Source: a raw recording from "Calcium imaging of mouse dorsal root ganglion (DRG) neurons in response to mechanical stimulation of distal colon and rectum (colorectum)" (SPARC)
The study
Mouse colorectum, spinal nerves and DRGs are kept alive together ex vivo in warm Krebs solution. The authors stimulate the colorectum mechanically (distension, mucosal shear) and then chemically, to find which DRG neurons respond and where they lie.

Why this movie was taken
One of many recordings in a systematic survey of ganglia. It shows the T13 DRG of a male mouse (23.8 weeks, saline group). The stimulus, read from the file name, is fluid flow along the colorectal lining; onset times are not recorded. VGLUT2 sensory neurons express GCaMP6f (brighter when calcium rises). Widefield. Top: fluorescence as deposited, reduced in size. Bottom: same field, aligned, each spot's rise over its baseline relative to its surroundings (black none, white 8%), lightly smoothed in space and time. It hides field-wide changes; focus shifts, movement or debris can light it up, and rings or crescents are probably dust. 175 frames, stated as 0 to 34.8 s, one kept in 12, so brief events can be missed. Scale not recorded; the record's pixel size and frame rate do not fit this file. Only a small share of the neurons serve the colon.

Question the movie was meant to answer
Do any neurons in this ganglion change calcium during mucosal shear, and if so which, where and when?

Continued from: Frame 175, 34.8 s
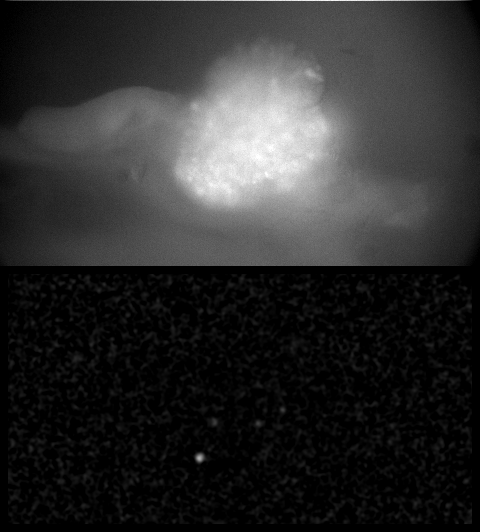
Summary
This T13 ganglion holds sensory neuron somata whose peripheral axons reach various tissues. Spikes that invade a soma open voltage-gated calcium channels, and GCaMP6f reports the entry. Pumps and organelles then clear the load.

About fourteen sites change locally. Four already held raised calcium at 0.0 s; three had cleared or mostly cleared by 7.8 s, but the bright lobe of the irregular lower group lasted until about 14 s. The upper neuron rose from about 1.0 s, reached about 22% above its surroundings in the unprocessed fluorescence, stayed nearly level until about 11.4 s, then recovered by about 20 s, as expected of a long spike train and a reversible load. The inward cell rose at 11.6 s and returned to baseline near 23.0 s. It rose again from 24.2 s, alongside a large mid-ganglion soma, while an upper-edge cell was already active; these mostly cleared between 28.2 and 34.6 s. A lower-margin neuron stayed bright from 32.0 s to the end. Much of the later activity is repetition: the inward cell, the bright lobe, the weakly recruited cell and two small lower cells each rose more than once at one position. Most neurons showed no detectable local rise.

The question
The movie answers partly. Some neurons very probably change calcium. The strongest cases are the upper neuron (1.0 to 20 s; frames 7.8 and 13.8 s), the inward cell (13.8, 26.4 and 34.8 s), the bright lobe (4.4, 17.2 and 24.6 s), the mid-ganglion soma (26.4 s) and the lower-margin neuron (34.8 s). The upper-edge cell and the weak flank site (13.8 s) are less secure because they lie near tissue edges, but the ganglion shifts very little and its sharpness does not follow their signals.

Whether shear caused any of this is not answered. Flow onset is unknown, rises were staggered, and four sites were raised from the start. In two other recordings of the same ganglion, one with shear and one probably with distension, sites matching the mid-ganglion soma were active again, and the inward cell's position was active in the distension recording, so activity in those two is not specific to this flow. They may be spontaneously active or respond to both stimuli. The local-contrast display also cannot exclude a ganglion-wide change. Stated times may be inaccurate: a related study recorded at 100 frames per second [PMC6513768], at which this movie would last 21 s.

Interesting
1. A few cells burst repeatedly. The inward cell rises near 11.6, 24.2 and 33.4 s, and a small cell on its other side rises briefly at about 21, 25, 27, 31 and 34 s. This could be intrinsic bursting or repeated input from an ending. I am fairly sure of the repetition, less of the weakest rises. Longer recordings with and without flow, then with the nerve cut or tetrodotoxin on the colon, would separate these.

2. The upper neuron stays raised for about 18 s, while small cells recover within two or three. Its level plateau bends sharply near 11.4 s and then decays with a time constant of about 4.5 s. The bend favours sustained firing that stopped, and the slow tail suggests a large load, perhaps buffered by mitochondria; both causes are guesses. Simultaneous electrical recording would test firing, and blocking mitochondrial uptake would test buffering.

3. Neighbouring cells were active in succession or together: the two upper cells, and the two lobes of the irregular group. Neighbours might excite each other through satellite glia. This is a weak guess, since chance could explain it; dye coupling between neurons and glia around neighbouring neurons was absent in 3-month mice and 3 to 23% at 8 to 24 months [PMC9916822], and satellite glia in uninjured mice did not respond in time with neuronal firing [PMC11024818]. Stimulating single cells, with and without gap-junction blockers, would test it.

